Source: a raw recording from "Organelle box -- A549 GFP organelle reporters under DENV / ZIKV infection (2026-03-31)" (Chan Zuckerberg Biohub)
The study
Live A549 human lung adenocarcinoma cells, each well carrying one GFP-tagged organelle marker, are imaged in 3D every 6 hours on a spinning-disk confocal, in two uninfected wells, one dengue-virus well and one Zika-virus well.

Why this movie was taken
It is one of 9 fields of dengue well C3 with the EEA1 marker, part of a systematic survey; nobody chose it for what it shows, and it may be uneventful. Left panel: GFP-tagged EEA1 (early endosomes), a maximum projection that may not span the cells' whole depth, shown with gamma 0.7; the brightest parts can saturate. Right panel: label-free phase of the same field, one plane. 0.352 µm per pixel. Only 4 frames, at 0, 6, 12 and 18 h after the first; filming began a few hours after virus was added, and the dose is not given. No channel reports which cells are infected. Cells can move, divide or detach unseen between frames. Contrast is fixed; bleaching, drift and focus are not corrected. Fields of one well may overlap and are not independent replicates.

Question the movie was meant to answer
Do the number, brightness or distribution of EEA1 spots, or the cells' shape and number, change over 18 h in the dengue-virus well, and does any change differ from uninfected or Zika-virus wells?

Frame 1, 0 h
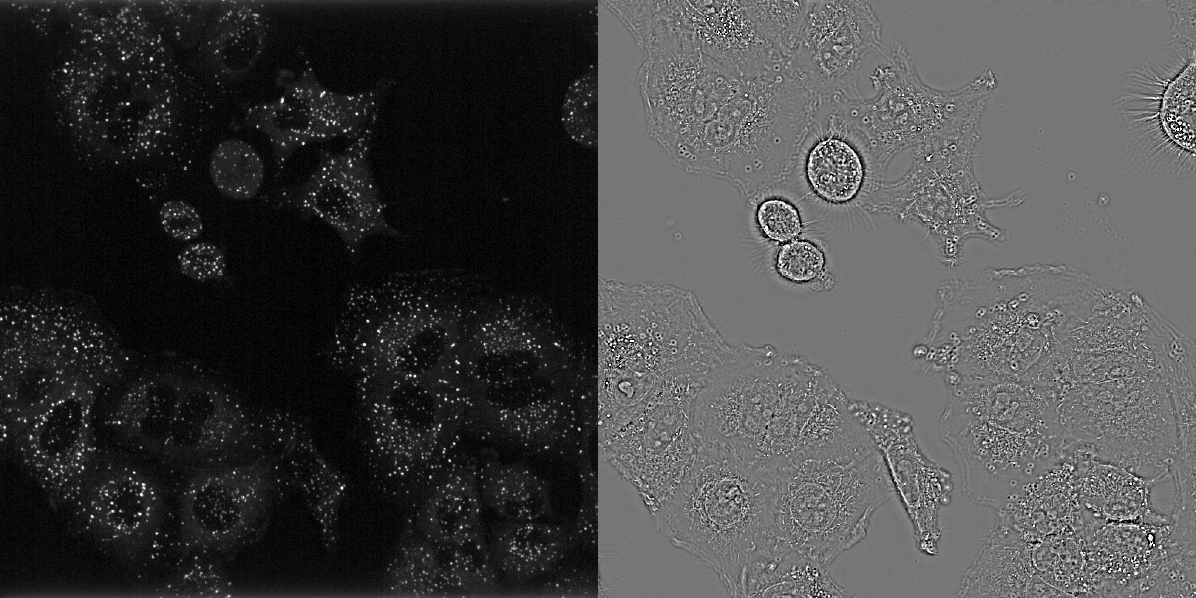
These A549 lung epithelial cells are sorting what they take up, and GFP-EEA1 marks the early endosomes that do it. From other work, EEA1 binds Rab5 and the lipid PI3P on these membranes and tethers them so that they can fuse, before cargo is recycled or sent toward lysosomes. Dengue virus enters by clathrin-mediated endocytosis, passes through early endosomes and fuses mostly in the late endosomes they mature into [PMC2592694]. Because filming starts hours after virus was added, the first entry is probably largely past. The series instead asks whether infection later remodels endosomes or harms cells, and nothing here shows which cells are infected.

For now the endosomal system looks ordinary: spread cells in islands hold many small, separate EEA1 spots throughout the cytoplasm, about 60 per 1,000 µm² of cell-covered area and denser around some nuclei, over a faint cytosolic pool that leaves the nuclei dark. Spot number and brightness already vary between cells.

Some cells are rounded. The largest central one keeps thin retraction fibres and has a raised diffuse EEA1 signal with no dark nucleus, as expected in mitosis once the nuclear envelope breaks down; it still carries a couple of dozen mostly dim spots. The two small touching cells beside it, the upper with a dark centre, are probably new daughters. Rounding from stress or detachment remains possible; whether they respread will help decide.

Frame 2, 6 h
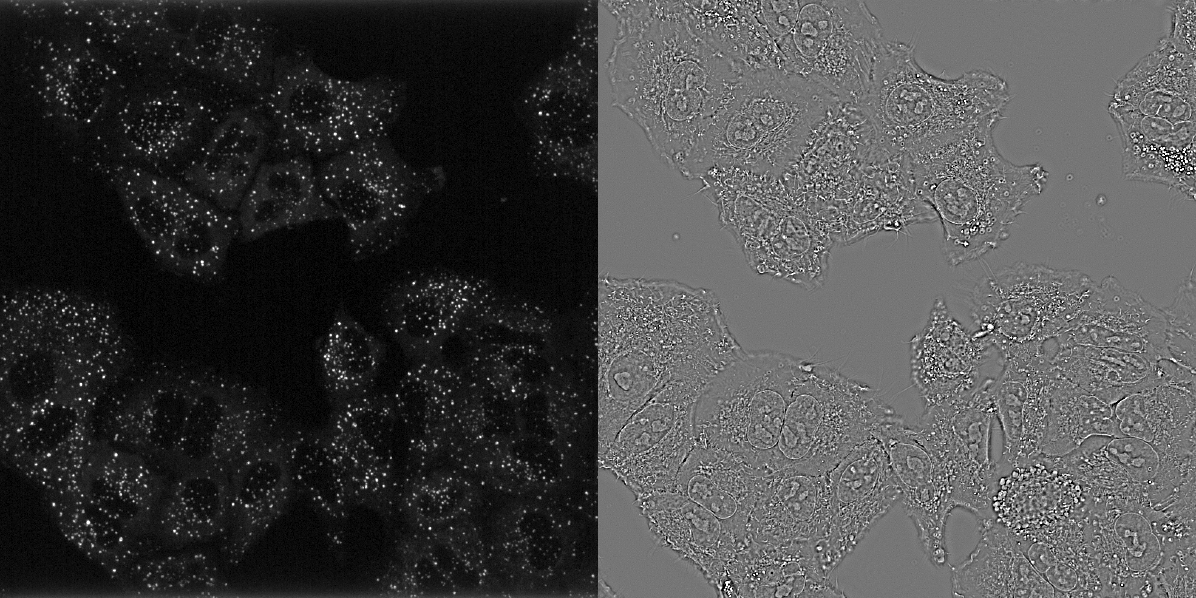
The rounded cells have flattened and rejoined the sheet, which supports division over stress or detachment. Where the large sphere sat there are now two adjoining cells with dark nuclei, probably its daughters with nuclear envelopes rebuilt. Each holds about 40 EEA1 spots, no fewer for its area than the field average, but the spots are dimmer than in the neighbours over a visible haze, so each endosome probably carries less EEA1. The two small touching cells have probably become the neighbouring spread patch, which is rich in bright spots. It has two nuclei with no clear boundary between them, so two closely joined daughters or one binucleate cell would both fit. The rounded cell at the right edge has also flattened. Six hours is ample for this, but the links rest on position and signal.

Cells now link the two lower islands through the formerly isolated spindle-shaped cell, by migration, spreading and perhaps division; cell cover rises from about 63 to 73% of the field. One cell in the lower right island is packed with coarse, refractile granules, possibly surface blebs, vacuoles or lipid droplets. Its EEA1 still forms separate spots around a dark nucleus, so it is not evidently dying, and similarly packed cells occur in an uninfected well, so dengue is not needed to explain it.

Early endosomes remain small, separate spots at an almost unchanged density, with no consistent clustering or enlargement. So far the sheet is expanding, without an evident dengue effect.

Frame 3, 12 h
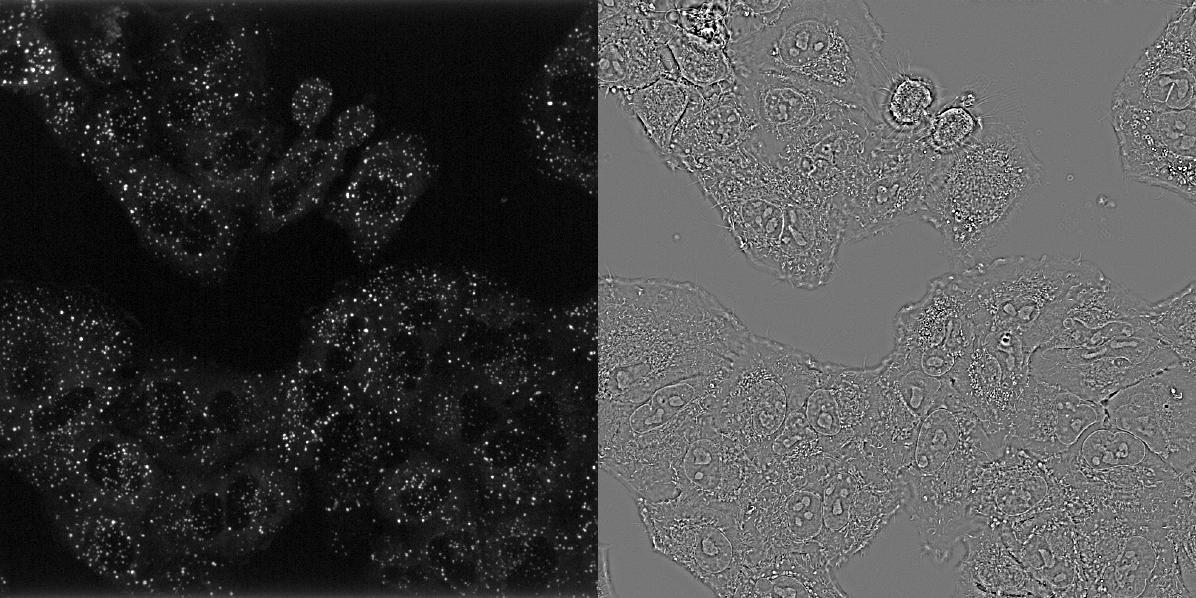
The sheet keeps expanding, with cells probably still dividing, and cell cover reaches about 76% of the field. At the free edge of the upper island, a flat, spot-rich cell has been replaced by two small, similar-sized rounded cells with retraction fibres. They are probably daughters of one division within these 6 h. Both already contain many separate EEA1 spots, as expected when endosomes are shared out between daughters. Two detaching cells remain possible; respreading would decide it.

The two hazy presumed daughters from earlier look much as before: each holds only a few more spots, so any return of cytosolic EEA1 to endosomes is slight. The junction between the lower islands has broadened into a continuous sheet, and the upper island's tip now reaches almost to it.

The coarse refractile granules in the lower right island have largely gone. A spread cell with a visible nucleus lies almost where the packed cell was, with a few bright beads along its border and a similar pattern of EEA1 spots in a faint haze. It is probably the same cell, recovered, so the granules were transient. At the upper left, cells now fill a corner that was empty, probably by moving in from outside the field. One has unusually bright, crowded spots, about three times the field's typical spot brightness, and nearby lies a dark refractile body, possibly a dying cell. Elsewhere endosomes remain small and scattered, at the same density over the cells, without a population-wide dengue effect.

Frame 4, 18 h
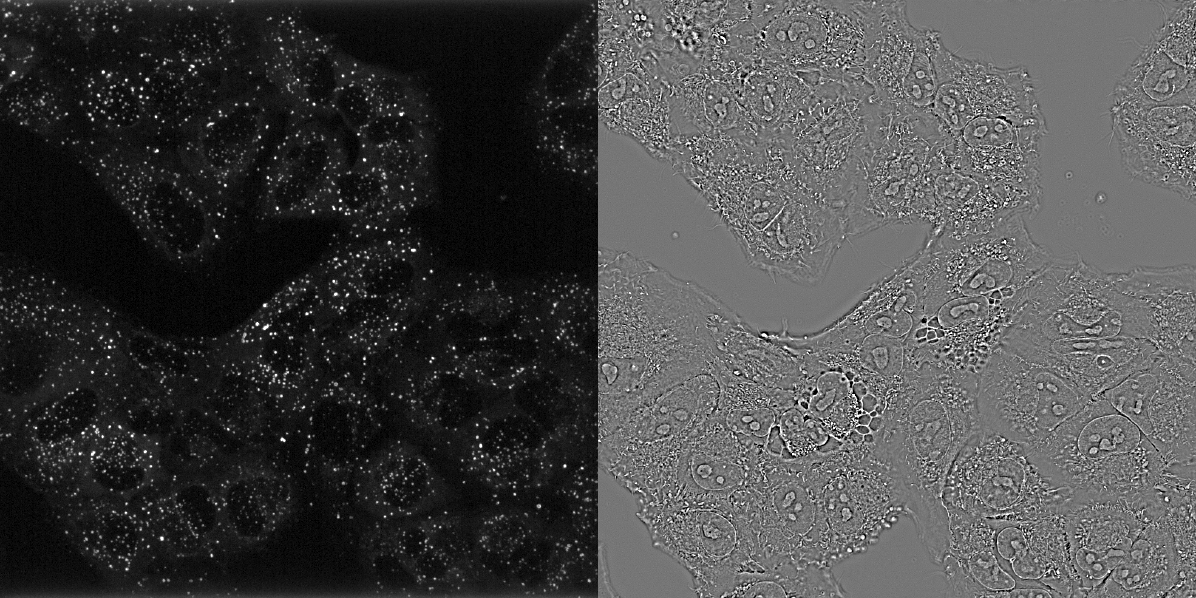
The two rounded cells at the upper island's edge are gone, and spread cells with clear nuclei crowd that lobe, which supports division over detachment. The lobe now touches the lower island, and a smooth concave edge spans the gap, possibly under actomyosin tension as the sheet closes.

The new event is vacuolation. In two patches of the lower island, at least two cells have filled with clear, phase-bounded compartments, mostly about 2–5 µm across and packed like a honeycomb beside and around the nuclei. This took no more than 6 h, and the cells stay in the sheet. EEA1 remains in small spots there, at ordinary density though dimmer in the lower patch, and does not outline the vacuoles as rings, so they are probably not simply swollen early endosomes. Swollen late endosomes or lysosomes, macropinosomes that have lost EEA1, or dilated ER are possible. In other work, Zika infection drives ER-derived vacuolation [PMC6971992], but stress could also do this, and infection is unmarked here. No such honeycomb was seen in three uninfected fields, one Zika field or another field of this dengue well, so it is rare rather than a general response.

The unusually bright cell at the upper left is no longer evident; a hazy cell cut by the same edge may be it, leaving the field. Refractile clumps remain near the earlier dark body, which fits a dead cell's remains. Across the field, early endosomes remain small and scattered, at about 60 per 1,000 µm² as at the start, with no clear population-wide dengue effect by 18 h.

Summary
Early endosomes receive internalised cargo, and in other work EEA1 tethers them for fusion before cargo is recycled or degraded. Dengue usually passes through them and fuses mostly in late endosomes [PMC2592694], but filming began hours after virus addition, so most initial entry was probably over. At 0 h, A549 cells formed separate islands with many small EEA1 spots, and several cells were rounded. By 6 h these had been replaced by spread cells; two hazy neighbours with dim spots were probably daughters of the large rounded cell. A second rounded pair at 12 h, already spot-rich, was replaced by spread cells by 18 h, again favouring division. Growth, spreading and migration together joined the lower islands by 6 h and connected them to the upper lobe by 18 h, as cell cover rose from about 63 to 82% of the field. One cell was packed with refractile granules at 6 h and had probably recovered by 12 h, when an unusually bright EEA1 cell appeared at the upper left, in a corner that cells had newly filled. At 18 h, at least two cells in the lower island contained clear vacuoles, while EEA1 spots stayed small and scattered.

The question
Mostly no change was found. EEA1 spots stayed dispersed and separate, with unchanged typical size and brightness. Detected spots rose from about 1,580 to 2,070, in step with cell cover, so their density held at 60–65 per 1,000 µm² of cell-covered area; number per cell was not measured. The same measure readily picked out the bright cell at 12 h, but small changes could be hidden by focus, bleaching or saturation. Cell number appears to increase, from roughly 27 to roughly 40 nuclei or rounded cells counted by eye, and shape changes mostly fit division and spreading. Between the first and last frames, density went from 66 to 61 in another dengue field, 70 to 68 in one uninfected well, 69 to 76 and 67 to 77 in two fields of the other, and 67 to 72 in a Zika field. The dengue fields lacked the rise seen in some others, but one uninfected field lacked it too, so this is within well-to-well variation. Granule-packed cells also occurred in an uninfected well. Honeycomb vacuoles were not seen in the five comparison fields, but they affect only a few cells of unknown infection status in one field, so no change can be assigned to dengue.

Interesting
1. Vacuoles mostly about 2–5 µm across filled a few cells between 12 and 18 h without EEA1-positive rims. They could be swollen late endosomes or lysosomes, EEA1-negative macropinosomes or dilated ER, the source of vacuoles in Zika-infected cells [PMC6971992]. I am confident of the vacuolation, but not of its origin or any viral cause. LAMP1, ER and dextran labelling, with dengue NS3 or double-stranded RNA staining, would test this.

2. The large rounded cell at 0 h had raised diffuse EEA1 and dim spots, and its presumed daughters at 6 h kept dim spots at ordinary density, about 40 each, with only a few more at 12 h. EEA1 may partly leave endosomes in mitosis and return slowly. Confidence is low: lineage is inferred, both small rounded pairs were spot-rich, and hazy cells that are not rounded occur in an uninfected well, so this may be ordinary cell-to-cell variation. Minute-scale imaging with chromatin and Rab5 or PI3P markers would test it.

3. A smooth concave edge spanned the joined islands at 18 h. A contractile actomyosin cable could help close the gap; confidence is low, because adhesion geometry alone may shape it and similar edges occur in an uninfected well. Actin and myosin imaging, laser cutting or myosin inhibition would distinguish these.

